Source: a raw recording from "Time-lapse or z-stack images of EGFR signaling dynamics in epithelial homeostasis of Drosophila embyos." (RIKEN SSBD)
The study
The authors ask how EGFR-ERK signalling and contact with the vitelline membrane bear on epithelial integrity. Control and zygotic Egfr[f24] mutant embryos were filmed intact or after infrared laser wounding.

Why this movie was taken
It is the wounded control, to compare with a wounded Egfr[f24] embryo. A living control embryo, ventral view at the start, was wounded at stage 11 (150 mW, 0.125 s). Wounds were aimed at the left side of the first thoracic segment, with imaging starting right after the pulse; the exact pulse time and position in the image are unknown. Top panel, grey: Par6-GFP (apical epithelial junctions). Bottom, same field: Par6-GFP green, histone-RFP (chromatin) magenta. Each frame is a maximum projection of 38 planes 0.5 µm apart, so depth is lost; 0.375 µm/pixel. There are 61 frames, one every 5 min, 0-300 min from the first frame. Four black frames are missing time points. The focus range was shifted during recording; there is no drift or bleaching correction. Smooth green-channel haze is probably vitelline membrane autofluorescence.

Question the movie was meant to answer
How do the wounded site and the surrounding epithelium of a control embryo behave over the hours after laser wounding?

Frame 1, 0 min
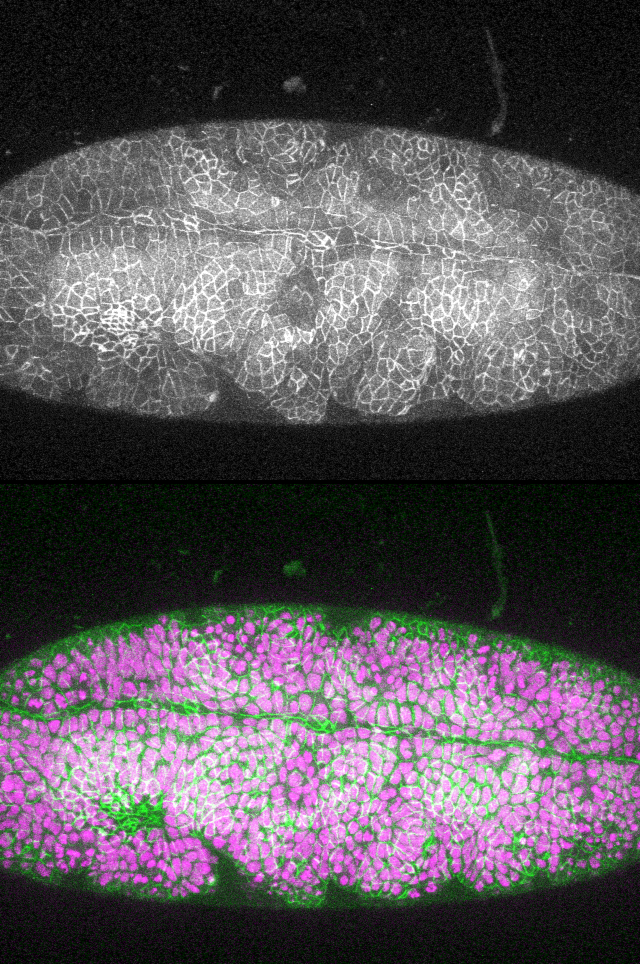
This is the ventral ectoderm of a stage 11 embryo, a single-layered sheet whose cells are sealed together near their apices. Par6-GFP marks that apical junctional zone and histone-RFP marks the nuclei. The sheet must stay closed while it is remodelled: at this stage neuroblasts leave it, segments form, organ primordia fold inward, and many cells divide, as the small, bright, condensed chromatin bodies scattered among the larger nuclei suggest. In other work, EGFR ligand from the midline patterns this ectoderm and supports cell survival. The experiment asks how a control sheet also copes with a laser hole, as a baseline for the Egfr mutant.

Most of the epithelium is intact, with continuous Par6 outlines on both sides of the ventral midline, where a narrow line of closely packed junctions runs along the body. To one side, cells have tiny, Par6-rich apices and no nuclei in the same place, which fits apical constriction with nuclei held basally. This is probably the salivary gland placode, so anterior is probably to the left. Wedges at the lateral margin look like segmental furrows.

Posterior to the placode, beside the midline, a patch about 14 µm along the axis and 23 µm across it has nuclei but almost no junctional Par6, apart from one short chevron-shaped trace near its centre, perhaps a remnant of broken junctions. It is my best candidate for the fresh wound, though rounded dividing cells or tissue sunk away from the surface could look similar.

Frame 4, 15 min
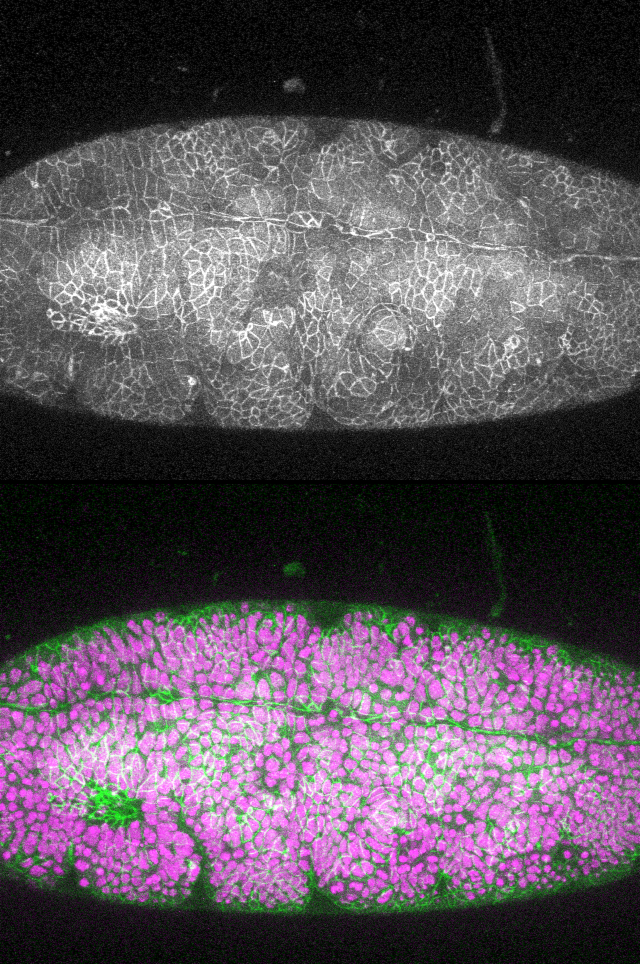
The ectoderm is dividing and already sliding. Bright chromatin bars and paired plates appear among the nuclei, most clearly in the lateral trunk behind the wound candidate, so a wave of mitosis is passing through the sheet. Patches of weak Par6 further posterior coincide with these mitotic figures, as expected when dividing cells round up and their outlines fade. Meanwhile midline, placode and trunk all move forward together by about 6-9 µm, with no clear difference along the body.

The candidate wound rides along and shows no clear closure. It stays about 15 µm wide along the axis but shortens across it, from about 23 to 18 µm. It holds rounded nuclei and a persistent Par6 chevron rather than mitotic figures throughout. Its lateral edge is Par6-rich, but no continuous rim or ring of stretched cells has formed.

The probable salivary placode is more active. Its small apices have gathered into a denser, elongated band beside the nucleus-free area, as expected if constricting cells pull neighbours inward, though the projection hides the depth. The lateral furrow just posterior to it also narrows.

Further posterior, cells lie in concentric arcs around a bulging group of large, strongly outlined cells. A weaker version sits one segment behind, so this is more likely serial patterning or local division than injury.

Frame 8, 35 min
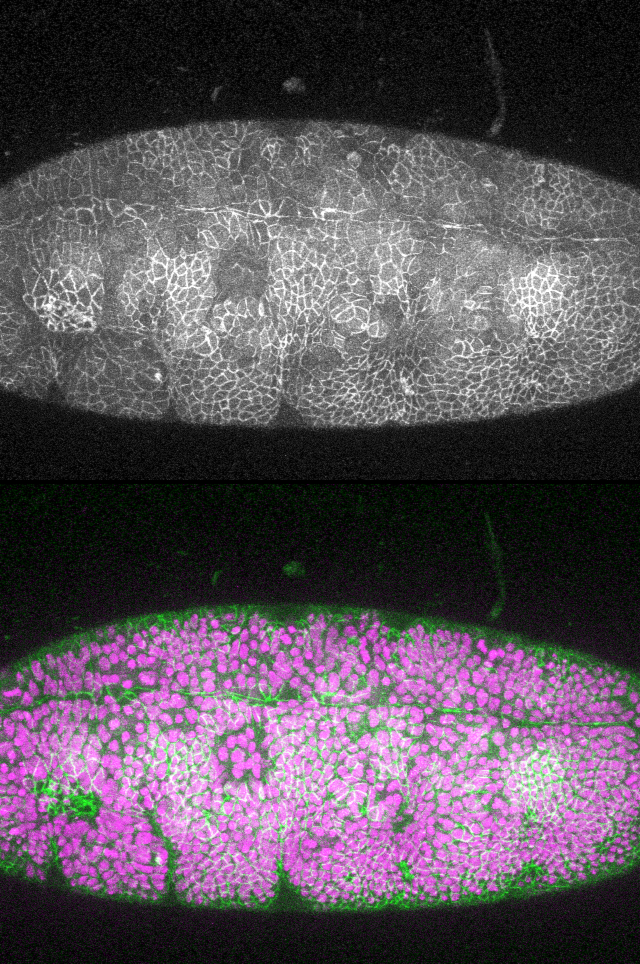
The ectoderm keeps sliding anteriorly as a sheet beneath a stationary eggshell. The placode region moves least, while the wound candidate, furrows and posterior trunk all advance by about 12-15 µm with no clear gradient, so the trunk is carried rather than compressed. This may be the start of germ band retraction, which in other work carries ventral tissue forward as the tail returns to the posterior pole; a slight roll of the embryo could contribute. The wave of division is ending: condensed chromatin bodies fall to about half, and posterior and lateral tissue that held mitotic figures is now a fine mosaic of small outlined cells and small, close-packed nuclei.

The candidate wound widens. It grows from about 15 to 20 µm along the axis and from 18 to 21 µm across it, so its area comes close to doubling. Tissue on either side moves at the same speed and its central Par6 chevron keeps its length of about 9 µm, so general stretch is not the cause. Its edges are probably being pulled back by tension, or more damaged cells are losing their apices. A nucleus-free margin opens around a cluster of rounded nuclei, perhaps damaged cells or deeper cells exposed below. The patch outlasts nearby division and lies about one segmental lobe behind the probable placode, where T1 is expected, which strengthens my case that it is the wound.

The concentric arcs loosen by 35 min without opening or sinking, which argues against injury there.

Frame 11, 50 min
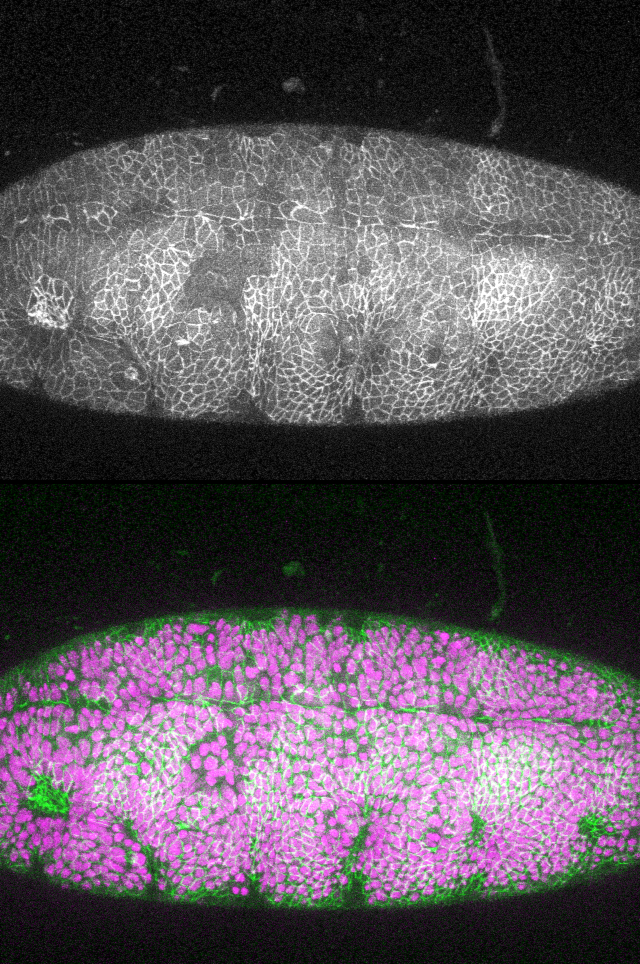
The germ band is now shortening as well as sliding. The probable placode moves anteriorly by about 6 µm, but successive furrows behind it move about 12 and then 17 µm, so the thoracic segments are compressed along the body axis. A simple roll of the embryo would not do this, which supports germ band retraction. Furrows also cut further toward the midline, and segmentally spaced Par6-rich spots come into view posteriorly, perhaps tracheal pits.

The probable placode gathers into one compact Par6 focus with cells stretched toward it, as expected for continuing invagination.

The candidate wound travels with the sheet but does not close. Its outline skews from squarish to oblique and its nuclei bunch together, probably through tissue deformation rather than healing, since no continuous Par6-rich rim appears. Most other Par6-poor patches have regained outlines, as cells finishing division would. This patch has lasted 50 min, too long for one round of mitosis, so damage or a persistent local sinking is more likely.

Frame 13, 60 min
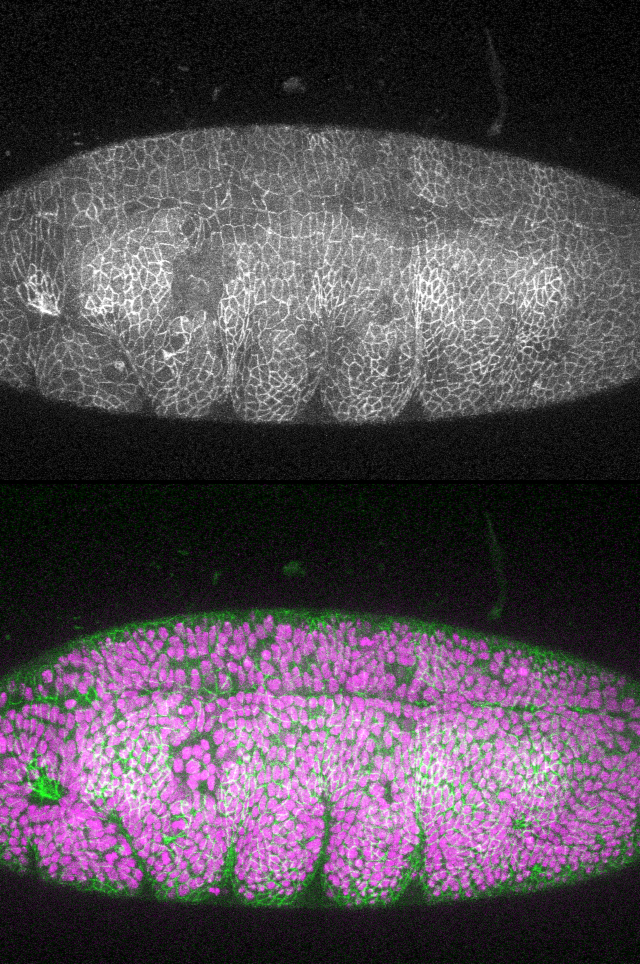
Germ band retraction is accelerating. The probable placode has advanced only about 2-3 µm, but the furrows behind it moved about 3, 7, 12 and 22 µm in turn, so each thoracic segment is shortened along the body axis by roughly 10-20%. The furrows also reach further toward the midline, and cells beside them have become narrow and stretched along the furrow, as expected if compression helps the sheet fold, perhaps together with active apical contraction. One posterior Par6-rich spot I called a possible tracheal pit now lies at the inner end of a lengthening furrow, so it may have been the furrow starting.

The candidate wound narrows along the body axis, from about 22 to 19 µm, but is no shorter across it. Its loss of width is close to that of its segment, so passive squeezing may explain most of it. The nuclei inside remain clustered, partly set off by a nucleus-free margin, and neither a continuous Par6 rim nor clear new outlines across the gap suggest active closure.

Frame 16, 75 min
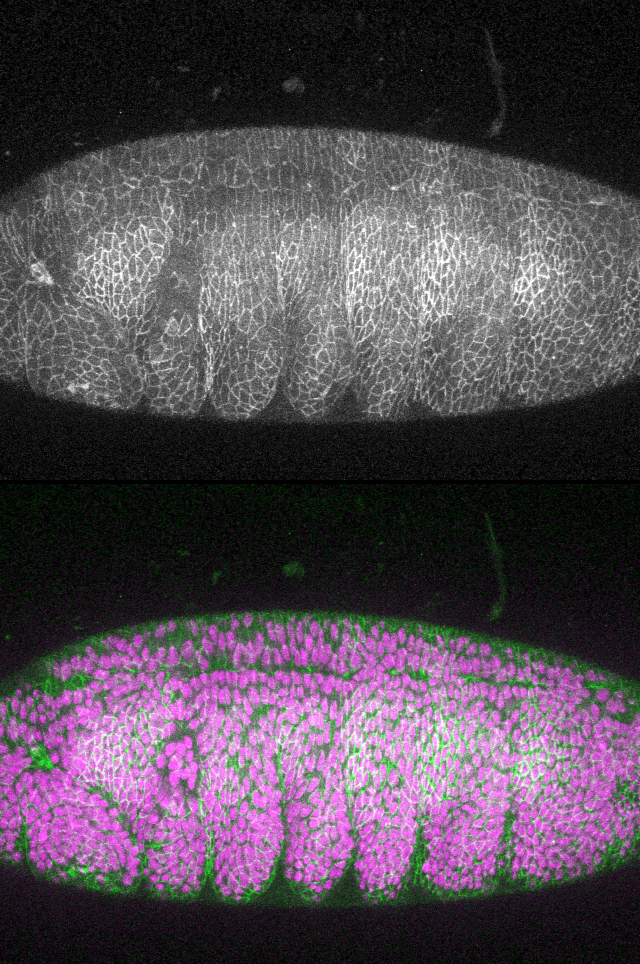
Germ band retraction continues at a steady pace, and compression now deforms individual cells. The probable salivary placode barely moves along the axis, while the four furrows behind it advance about 2, 8, 16 and 25 µm, so the lobes between them shorten by another 20-25%. Between the furrows and midline, most cells and many nuclei become narrow and stretched across the body axis. This change of shape probably accounts for much of the shortening, as in other studies of retraction. The spot I once read as a possible tracheal pit becomes a full segmental furrow, and another forms behind it. The placode's Par6 focus shrinks, consistent with its apices sinking inward.

The candidate wound narrows by about a fifth, tapers toward the midline, and its nuclei pack into a column. Its narrowing matches that of its segment, while its length across the axis does not shrink, so passive deformation remains sufficient. Without a Par6-rich rim or a complete junctional network across it, I still see no active closure.

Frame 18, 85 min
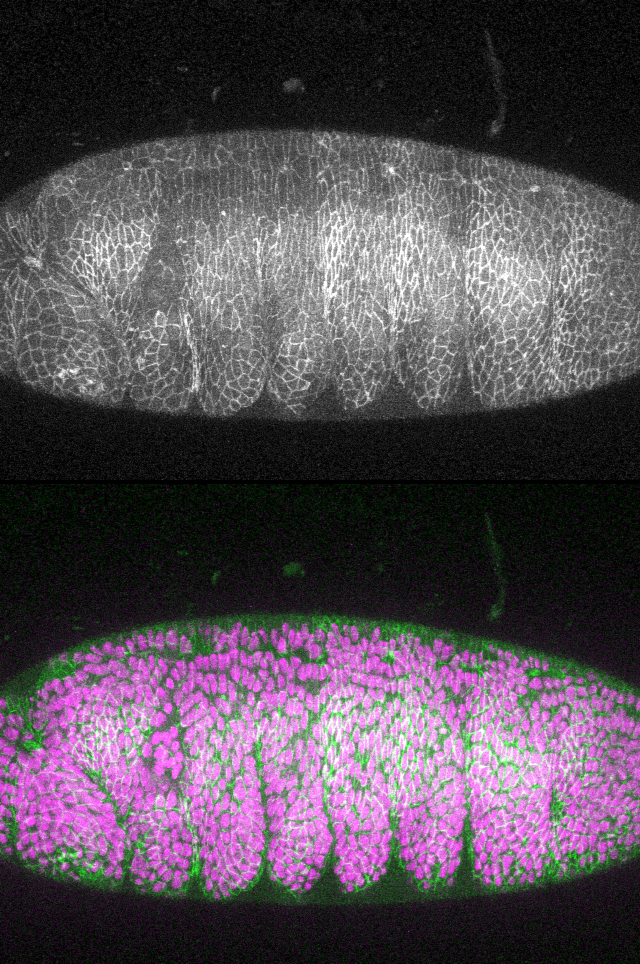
Germ band retraction continues, but the shortening has shifted toward the posterior. The probable salivary placode and the next four furrows now move forward almost as a block, by about 3-7 µm, so the lobes between the middle furrows hardly shorten. The two furrows behind them advance about 10 and 16 µm, and those posterior lobes lose nearly a fifth of their length. Anterior segments may be nearing their final compact form while the abdomen is still drawn in. Another furrow sharpens posteriorly, and cells beside the furrows stay narrow across the body axis. Along the midline, the nucleus-poor groove breaks into short gaps, perhaps as flanking cells come together, though focus could contribute.

The candidate wound rides forward about 6-7 µm with its neighbours and keeps its wedge shape and clustered nuclei. It narrows only slightly as compression eases around it, which fits passive deformation. It shows no continuous Par6 rim or restored junctional network, so repair remains unproven.

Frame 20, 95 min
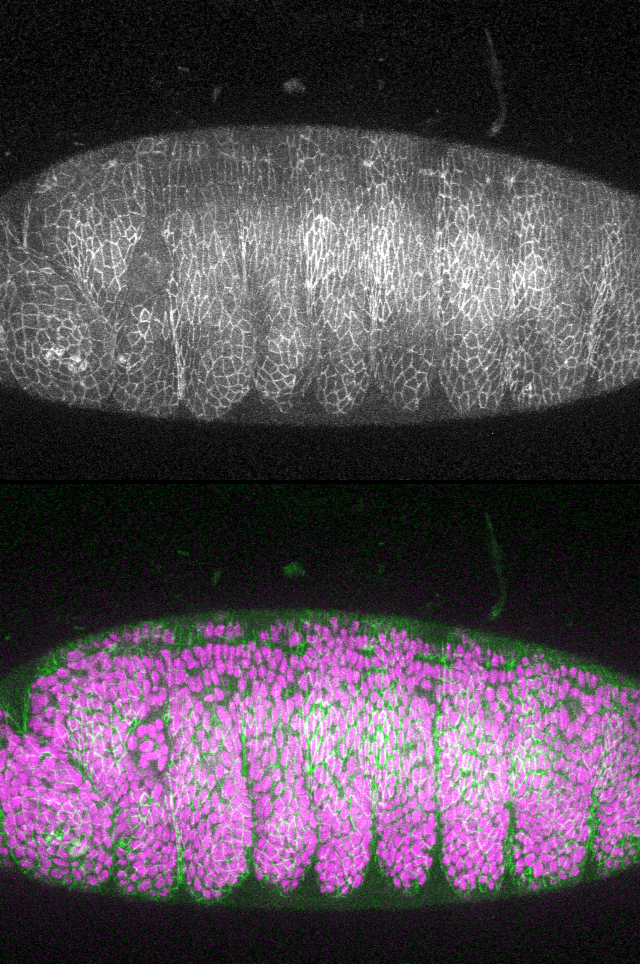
Germ band retraction continues, and the zone of strongest shortening keeps moving posteriorly. The furrows behind the wound advance about 6-8 µm, nearly together, while the two most posterior ones already tracked advance about 11 and 18 µm, so the lobe between them loses roughly a fifth of its length. Another furrow enters view behind them. The midline also shifts slightly sideways, so some rolling probably accompanies retraction.

The candidate wound changes from a wedge to a smoother spindle without a clear loss of width. It measures about 12-15 µm along the axis at 85 min and 13-15 µm at 95, depending on the level chosen. Its nuclei stay clustered inside a nucleus-free margin, and the short Par6 chevron at its centre persists, so this is still the same gap. The narrowing that accompanied compression of its segment has therefore paused as that compression moved away, as expected of a passive gap. Par6 forms no continuous bright rim and no junctions cross the gap, so closure remains unproven.

Anteriorly, the probable placode's rosette gives way to a nucleus-poor cleft, perhaps because its apices have been internalised. The adjacent head lobe, probably gnathal, shifts toward the midline with its Par6-rich cell cluster.

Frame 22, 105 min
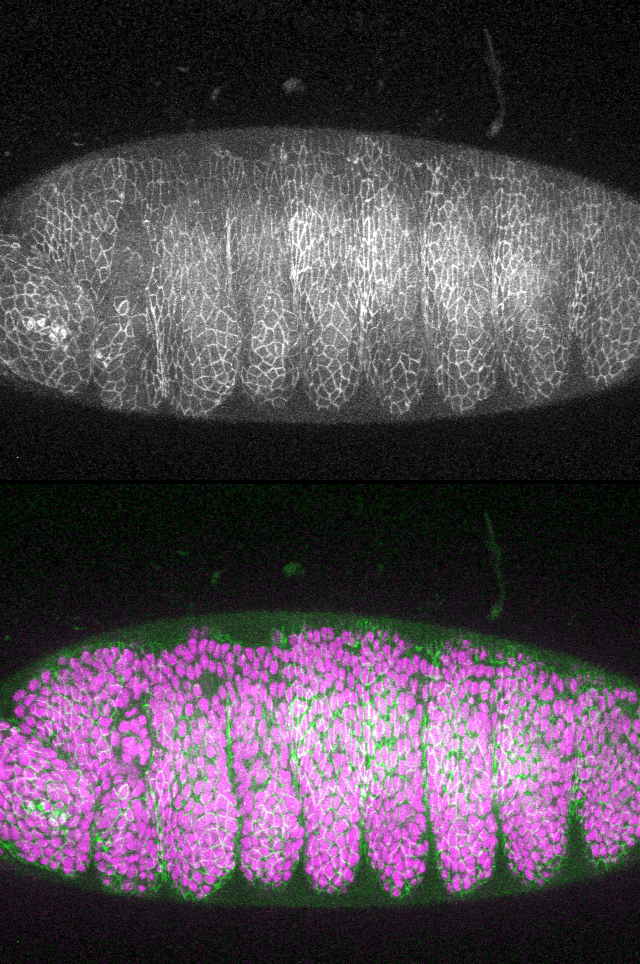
Retraction is easing, and the strong gradient in axial movement has disappeared. Most trunk furrows still advance about 3-6 µm, but those beside the wound now move slightly more, about 7-8 µm. The lobe just behind the wound lengthens a little, with rounder cells toward its lateral end, so compression there has probably relaxed.

The probable gnathal lobe moves independently: its Par6-rich cluster shifts about 6 µm forward and 11 µm toward the midline, while nearby trunk tissue drifts only about 3 µm sideways. This resembles the ventral convergence of gnathal lobes known from other embryos. Nuclei along the opposite margin disappear from view, through slight rolling or a shifted focal range.

The candidate wound stays about 13 µm wide along the axis, a change within measurement error, and its nuclear cluster keeps its size. With its segment no longer shortening, the gap no longer narrows either, so nothing here calls for active contraction. At its lateral edge one small cell stands out with a bright Par6 outline. No Par6-rich rim or junctional network restores the gap, so closure remains unproven.

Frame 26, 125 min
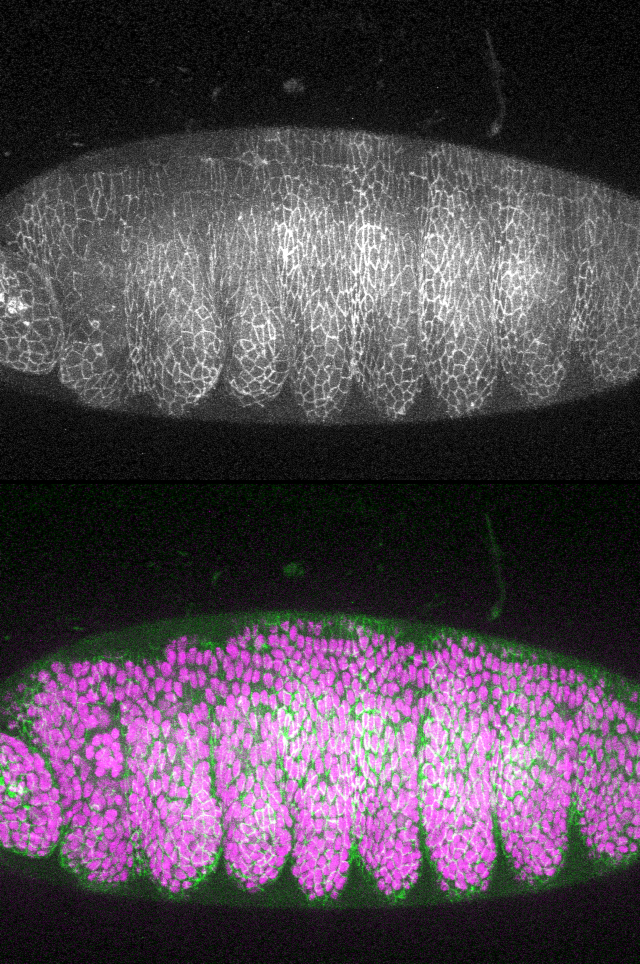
The pull on the trunk has reversed: posterior retraction is nearly spent, and movement is now strongest at the anterior end. The gnathal lobe's Par6-rich cluster moves about 12 µm forward and 7 µm toward the midline. The candidate wound and its flanking furrows also advance about 12 µm, while mid-trunk furrows move 4-6 µm and the most posterior ones only 1-2 µm. The lobe just behind the wound lengthens from about 28 to 34 µm, confirming that compression there has given way to stretch. Gnathal movements probably draw the thorax forward. The ventral trunk also shifts sideways by about 3-8 µm, opposite to the gnathal lobe and most in T1, so the two tissues slide past each other; a slight roll probably contributes.

The wound's nuclei stay packed in a rounded cluster with a nucleus-free margin, about 13 µm across, so the earlier narrowing has stalled. Par6 outlines fade around the wound and toward the head, probably as that apical surface leaves focus, so its edge cannot be judged and closure remains unproven. Lateral to it, a cell with a bright Par6 outline shrinks its apex, perhaps before leaving the sheet.

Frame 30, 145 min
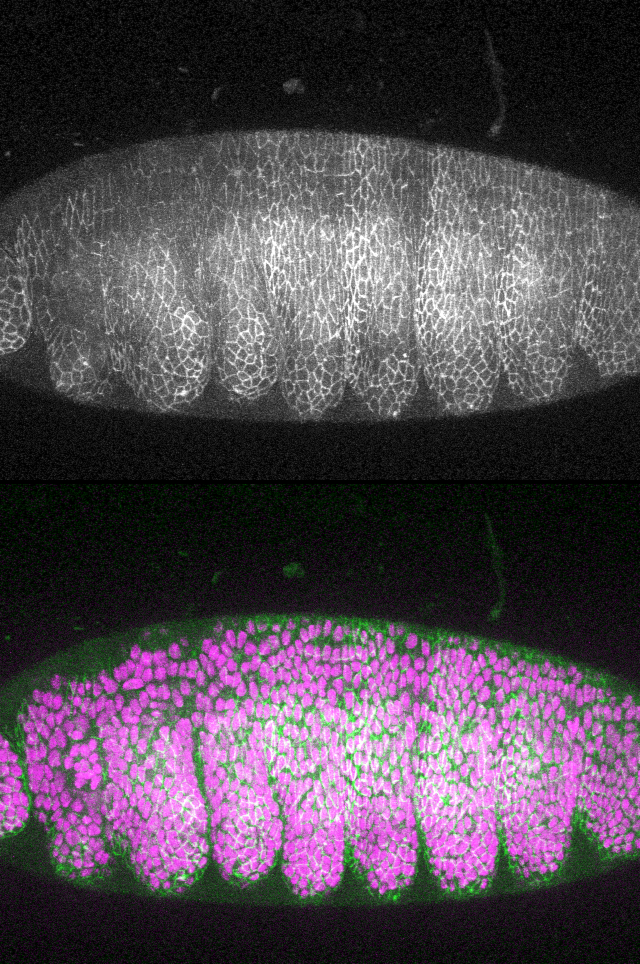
The anterior ectoderm is still being drawn forward while the posterior trunk stays almost anchored, so the ventral sheet stretches rather than shortens. The gnathal lobe advances about 11 µm and partly leaves the field. The furrows behind it move about 8, 5, 4, 3 and 1 µm in turn, and the last ones do not advance. The lobe behind the wound lengthens by a further 2-3 µm. A wedge opens between the gnathal lobe and T1, suggesting head movements pull on the thorax without carrying it along fully. The thoracic midline region also shifts 4-6 µm sideways, probably through slight rolling.

The candidate wound moves with T1, and its cluster stays about 12-13 µm along the axis, so closure has not progressed. Its nuclei remain rounded and unfragmented, which fits living, perhaps deeper, cells better than debris. Par6 is still too hazy here to judge resealing. Lateral to it, the small bright-outlined cell is no longer distinct; Par6-rich points nearby could mark its exit, but I cannot track it securely.

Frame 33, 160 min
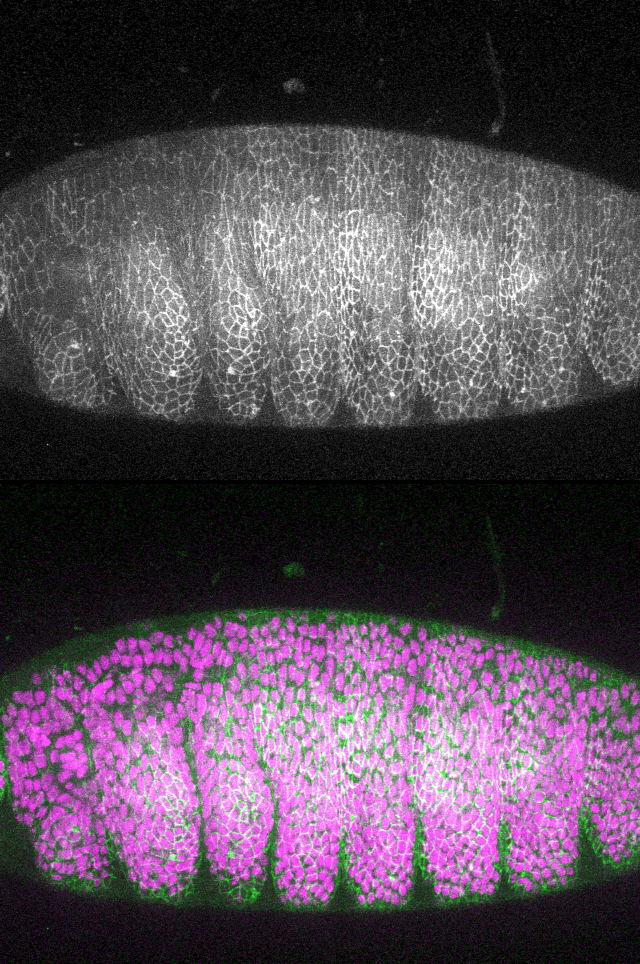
The head end still draws the ectoderm forward, but the pull now dies out within the thorax. The gnathal lobe almost leaves the field, moving by about 9 µm or more. The candidate wound advances about 6 µm, the lobe behind it only 3 µm with little change in length, and the abdominal furrows hardly move. Stretch is therefore probably concentrated in T1, while retraction looks finished posteriorly. The trunk also begins a clear sideways movement: T1 shifts about 3-4 µm and the abdomen 7-9 µm toward the midline side, with both flanks going the same way. That fits the embryo rolling in its shell, with the head end lagging.

Cells around the candidate wound regain visible Par6 outlines, helped by a slightly different focal range. Within this recovered network the patch still has no clear outlines, which favours a persistent loss or sinking of apical surface over earlier blurring alone. Its nuclear cluster stays about 12 µm across with a nucleus-free margin. No bright rim has formed, so closure remains unproven.

Just lateral to it, T1 cells now form arcs around a Par6-rich spot. This may be a local infolding, or cells deformed beside the damage; similar spots in T2 and T3 suggest normal, perhaps sensory or appendage, primordia.

